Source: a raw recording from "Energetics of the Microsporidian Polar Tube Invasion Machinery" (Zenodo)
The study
The authors examine the energetics of the polar tube, the invasion apparatus of microsporidian parasites. In these experiments, live Anncaliia algerae spores are filmed in a polar tube firing (germination) assay in media containing 0, 0.5, 1, 2, 3 or 4% methylcellulose, a thickener that raises viscosity; 0% is the control.

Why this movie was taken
It is one of many single-spore recordings, numbered within each condition, collected to compare firing across viscosities. This is spore 4 at 3%. One greyscale transmitted-light channel (exact contrast method uncertain), with no fluorescent marker; brightness reflects refraction and focus. Single panel, 21.0 by 53.4 µm, 0.0762 µm per displayed pixel after 2x enlargement. 200 frames, 7.59 ms apart (about 132 per second), 0 to 1.51 s. Time 0 is only the clip start; the germination trigger, its timing and the temperature are unknown. The authors cropped in space and time around one spore, but other spores and their tubes may be in view. All frames are kept, with light smoothing and a fixed nonlinear contrast curve that boosts faint detail near background grey. No printed clock or scale bar.

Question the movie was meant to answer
How does polar tube firing proceed over time in a medium thickened with 3% methylcellulose, for comparison with other viscosities?

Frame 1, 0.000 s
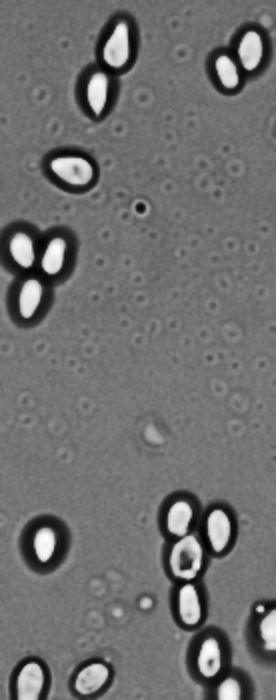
These are dormant-looking spores of *Anncaliia algerae*, each a walled cell packed around a spring-loaded invasion device. From other work, a long polar tube lies coiled inside, attached at the thinner-walled apex by an anchoring disc, with the membranous polaroplast at the front and a vacuole at the rear. On germination, pressure, probably osmotic, is thought to build until the apex ruptures. The tube then turns inside out as it shoots forward, growing at its tip to many times the spore length in about a second or less, and the infectious sporoplasm squeezes through it toward a host cell. Thickening the medium with methylcellulose tests which fluid resists this motion: drag on the outside of the tube, or flow and friction within the spore and tube.

At clip start no spore shows an extruded tube. Most keep bright, strongly refractile interiors, which fits dense, unemptied contents. The solitary teardrop spore in the close-up is intact, with its narrower end probably the apex and a small grey patch toward its broad end that could be the posterior vacuole, though focus could also produce it. A mottled spore in the lower cluster may be damaged or differently filled. Whether any spore has already been triggered internally cannot be seen.

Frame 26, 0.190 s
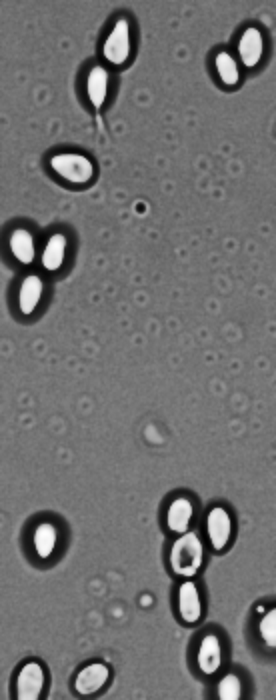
The lower spore of the upper pair has germinated: its apex has given way and the polar tube is starting to emerge. Its bright contents already tapered to a point at this end at clip start, perhaps an early sign of apical protrusion. A short projection first becomes clear between about 0.09 and 0.13 s, and by 0.19 s it reaches roughly 2–3 µm beyond the spore, so average extension so far is only a few tens of µm per second. That is modest for a species whose tube can reach about 300 µm/s (PMC10468886); this may be an initial slow phase, or the tube may be foreshortened as it leaves the focal plane.

As the front picks up speed at the end of this interval, the spore jumps backward by about 0.2 µm, more than the slow drift it had shared with its neighbours. This is probably recoil from driving the tube into a viscous medium.

The projection looks forked, probably the two refractile edges of a tilted or defocused tube, though expelled apical material is possible. The spore interior is as bright as before, so no loss of contents is detectable. The other spores, including the solitary teardrop, show no firing.

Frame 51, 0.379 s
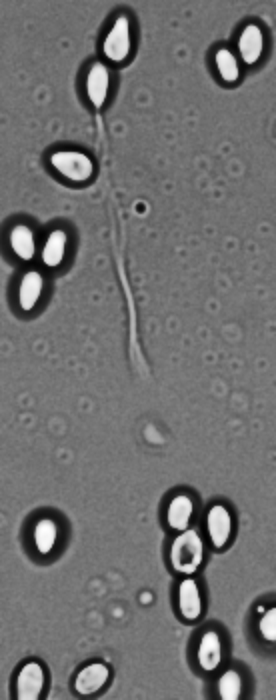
The germinated spore is now in rapid firing: its polar tube lengthens from about 2 µm to about 20 µm in projection, passing the teardrop spore into open medium. The tip advances at roughly 60 µm/s until about 0.29 s, then speeds up to about 150 µm/s or more by the end. So 3% methylcellulose does not prevent fast extension here, and the earlier crawl was probably an initial slow phase, though part of the acceleration could come from the tube tilting into the focal plane.

Segments already laid down largely keep their path while the front moves on, as expected if the tube everts at its tip rather than sliding out whole. Drag would then act mainly near the front instead of along the whole tube. The spore's backward jump ends by about 0.21 s, and it then stops drifting although most of its neighbours continue, so the extended tube may be anchoring it.

The paired lines merge into one bright filament where the tube is better focused, supporting the defocus explanation for the fork. From about 0.24 s the spore's bright interior starts to widen and dim while unfired spores stay constant. Incoming water diluting the contents, or contents entering the tube, could do this. The other spores remain unfired.

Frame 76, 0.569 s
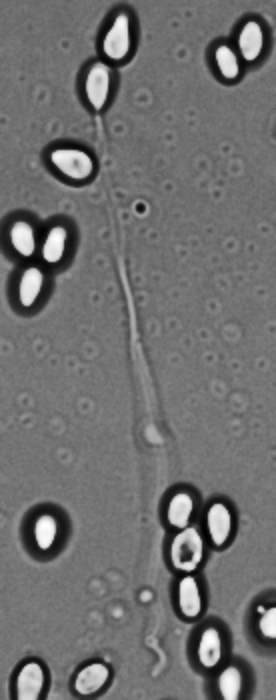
The germinated spore drives its polar tube through its fastest phase and then slows. The tube more than doubles, from about 20 to 43 µm in projection. Its front covers roughly 14 µm by 0.44 s, peaking near 300 µm/s, then settles to about 50–70 µm/s. These speeds are approximate, because much of the distal tube is out of focus, broadened into faint paired lines, and travel in depth is not counted. The slowing probably reflects falling driving pressure, rising friction along a longer tube, or both; one 3% spore cannot separate these from external drag.

Tube already laid down again stays nearly in place while the front advances, supporting tip eversion. By 0.54 s the leading end returns to focus as a sinuous, kinked segment, perhaps from local buckling against the viscous medium or a naturally wavy path.

The pale patch beside the tube predates its arrival and stays put, so it is not emerging sporoplasm. The spore interior continues to widen and dim through this fast phase, and a grey patch forms inside it, behind the apex. No unfired spore changes like this. The posterior vacuole, which is thought to swell during germination (PMC10381864), could be expanding, or contents could be leaving. No cargo is visible at the tip, and the other spores remain unfired.

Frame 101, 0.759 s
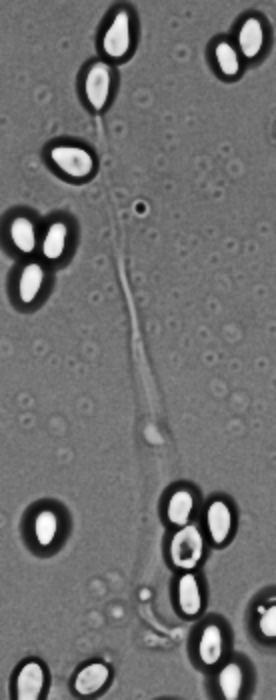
The polar tube stops gaining reach, and its far end folds instead. The tip gets to about 44 µm from the spore by roughly 0.60 s. The terminal segment then bends toward the adjacent spore chain, most abruptly between 0.63 and 0.67 s, and by 0.76 s ends in a hook about 40 µm away. The visible terminal segment changes course more than length, so fast extension has probably ended, about half a second after the projection appeared, although growth out of focus could be missed.

The folding weakens the idea of a path fixed once laid down, at least distally, while the proximal tube holds its line. Late pushing from behind against viscous resistance could buckle a flexible end; relaxation, contact with a spore or motion in depth are alternatives.

The spore interior has nearly stopped widening, but its grey patch keeps darkening, so internal change continues more slowly once fast extension ends. No sporoplasm droplet is recognizable at the tip. The bright dot beside the bend was already there, so it is not evidence of cargo release. No other spore fires.

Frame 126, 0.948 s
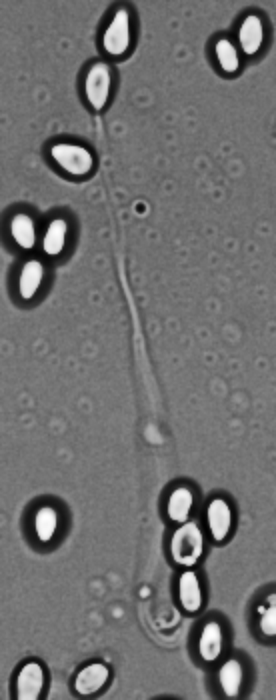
The far end of the polar tube winds from a hook into a compact loop roughly 3 µm across, beside the spore chain. The kinked end shifts little until about 0.82 s. It then turns up toward the chain, and by 0.92 s an inner curl lies within a separate outer arc. The visible terminal contour seems to grow by a few µm while reach does not. If real, this is slow residual extension of roughly 20 µm/s; tube returning to focus could mimic growth.

Tube still fed from behind into a stalled, flexible end would probably coil like this, perhaps helped by the viscous medium or the neighbouring spores. Neither is required, because fired tubes in the unthickened controls of this dataset also end in hooks or coils; elastic relaxation is an alternative. The small beads at the folds are probably tube seen end-on, not sporoplasm.

The proximal tube stays in place. Inside the fired spore the grey patch becomes clearly darker within a still bright rim, so its contents keep rearranging or diluting after the tube has reached its limit. No other spore fires.

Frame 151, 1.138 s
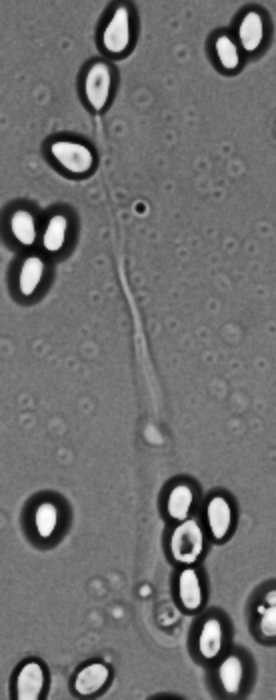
The polar tube has essentially finished extending, and what activity remains outside the spore is confined to its far end. Beside the spore chain, the inner curl gradually changes from open crescents into a rounder, beaded body roughly 2–2.5 µm across, while the outer arc around it fades. The front gains no reach, and there is no clear sign that the slow residual growth suggested earlier continues.

The curl may be winding tighter as the last pressure pushes tube into a stalled end, or relaxing elastically and tilting in depth. A small droplet of sporoplasm starting to collect at the tip would also look rounded, so I would now leave that open rather than treat the beads as tube alone. The fired spore does not rule this out: its grey central patch darkens further, which fits dilution or loss of contents, although brightness cannot measure how much has left.

The proximal tube keeps its path, consistent with extension having ended and the thick medium damping sideways motion. No other spore fires.

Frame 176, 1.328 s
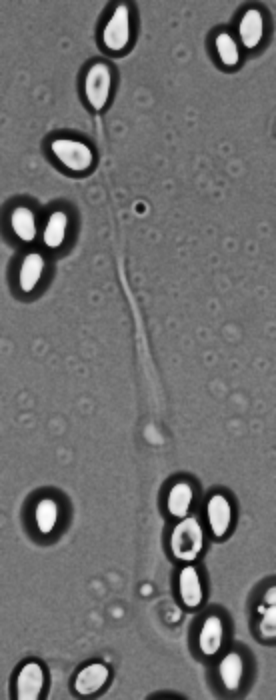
The fired polar tube is now nearly at rest. From the spore apex to mid-length it keeps the same path throughout, and its front gains no reach, so the driving pressure has probably been spent or is balanced by resistance in the tube and medium. Only the far end still changes. Beside the spore chain, the curl shifts by about half a micrometre toward the chain and shrinks from a beaded ring to a small partial curl with one bright point, while the faint outer arc draws in around it.

Slow relaxation or tilting of the coiled end out of focus would explain this better than further extension. A collecting sporoplasm droplet should swell or hold its size, so the shrinking outline weakens that possibility, though defocus could hide one.

Inside the germinated spore the dark central patch has stopped darkening, so the main internal change is over. The lack of a droplet about 1.2 s after the tube appeared does not show that delivery is delayed or blocked: the whole process is reported to take about 1.6 s in this species (PMC10468886), and in an unthickened control of this dataset a droplet formed about 1.3 s after the tube appeared. No other spore fires.

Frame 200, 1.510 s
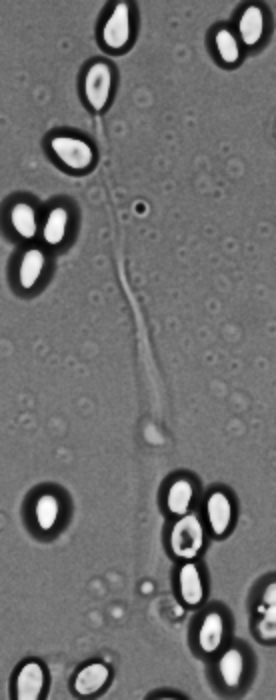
The fired apparatus is now almost static. The polar tube holds its path from the spore apex to mid-length and gains no reach, so eversion has stopped and any remaining pressure is too weak, or too strongly resisted, to advance it. At the far end, the small curl's bright point creeps roughly half a micrometre, closing on the spore chain, inside a faint rounded outline. Slow relaxation, tilting or weak flow would explain this. The neighbouring chain and the three-spore cluster also drift by 0.2–0.3 µm, so part of the curl's shift may be passive.

No swelling droplet can be recognized at the tip, although a small defocused one could be hidden there. The germinated spore keeps the dark central patch that it lacked before firing; similar-looking patches in some unfired spores were there from the start. Brightness cannot measure partial emptying. The clip therefore shows tube firing at 3% methylcellulose, with most reach gained within about half a second, and ends about 1.4 s after the tube appeared, too early to say whether sporoplasm delivery failed. No other spore fires.

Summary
A microsporidian spore stores its polar tube as a coil and, in the accepted model, uses internal pressure to evert it and deliver sporoplasm to a host cell. Here one of about eighteen *Anncaliia algerae* spores fires. Its tube first appears at 0.09–0.13 s and creeps to 2–3 µm by 0.19 s. As it speeds up, the spore jumps back about 0.25 µm, probably in recoil. The tube then accelerates to about 20 µm by 0.38 s, peaks near 300 µm/s around 0.38–0.44 s, and slows to a maximum reach of about 44 µm near 0.60 s. The laid-down proximal tube holds its path while the front advances, as tip eversion predicts. From 0.63 s the far end folds, coils by 0.95 s, then shrinks and fades, probably through relaxation or defocus.

The spore's interior widens and dims from about 0.24 s, mostly during fast extension, and a central patch darkens until about 1.14 s. Water entry, vacuole swelling or partial emptying is possible. No sporoplasm droplet is recognizable.

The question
The movie answers this partly. In 3% methylcellulose, firing proceeds as slow emergence, rapid extension, slowing, then arrest with distal coiling. Most reach is gained within about half a second of the tube's appearance. Frames from about 0.09 to 0.60 s show the extension; those at 0.379 and 0.759 s bracket much of it, and those at 1.138 and 1.510 s confirm arrest. Reach and speed are projected minimum estimates because much of the distal tube is out of focus. Cargo delivery is unresolved: the clip ends about 1.4 s after the tube appeared, whereas the whole process is reported to take about 1.6 s in this species (PMC10468886). One spore cannot show whether viscosity changed firing or where energy was dissipated.

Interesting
1. The far end coils after reach stops. Continued pushing into a stalled, flexible end could buckle it; elastic relaxation or spore contact could too. Two unthickened control spores in this dataset also end in hooks or coils, so neither high viscosity nor neighbours are needed. Confidence is moderate for folding, low for cause. Fast volumetric imaging of contour length, with isolated spores, would test this.

2. The fired spore's interior dims and gains a dark patch, while unfired spores stay nearly constant. Another spore firing at 3% changes in the same way. This could mean hydration, vacuole expansion or partial emptying. Confidence is high for the change, low for its cause. Quantitative phase imaging with labelled sporoplasm nuclei would distinguish these.

3. The fired spore drifts with its neighbours until its tube emerges, jumps back, then stays fixed while most unfired spores go on to drift 1.4–2.5 µm over the clip. It was therefore not firmly stuck beforehand, and the tube may anchor it, through adhesion or drag. The same halt occurs in another firing spore at 3%. Confidence is high for the halt, low for tube adhesion. Comparing firing on passivated glass and far from surfaces would test it.

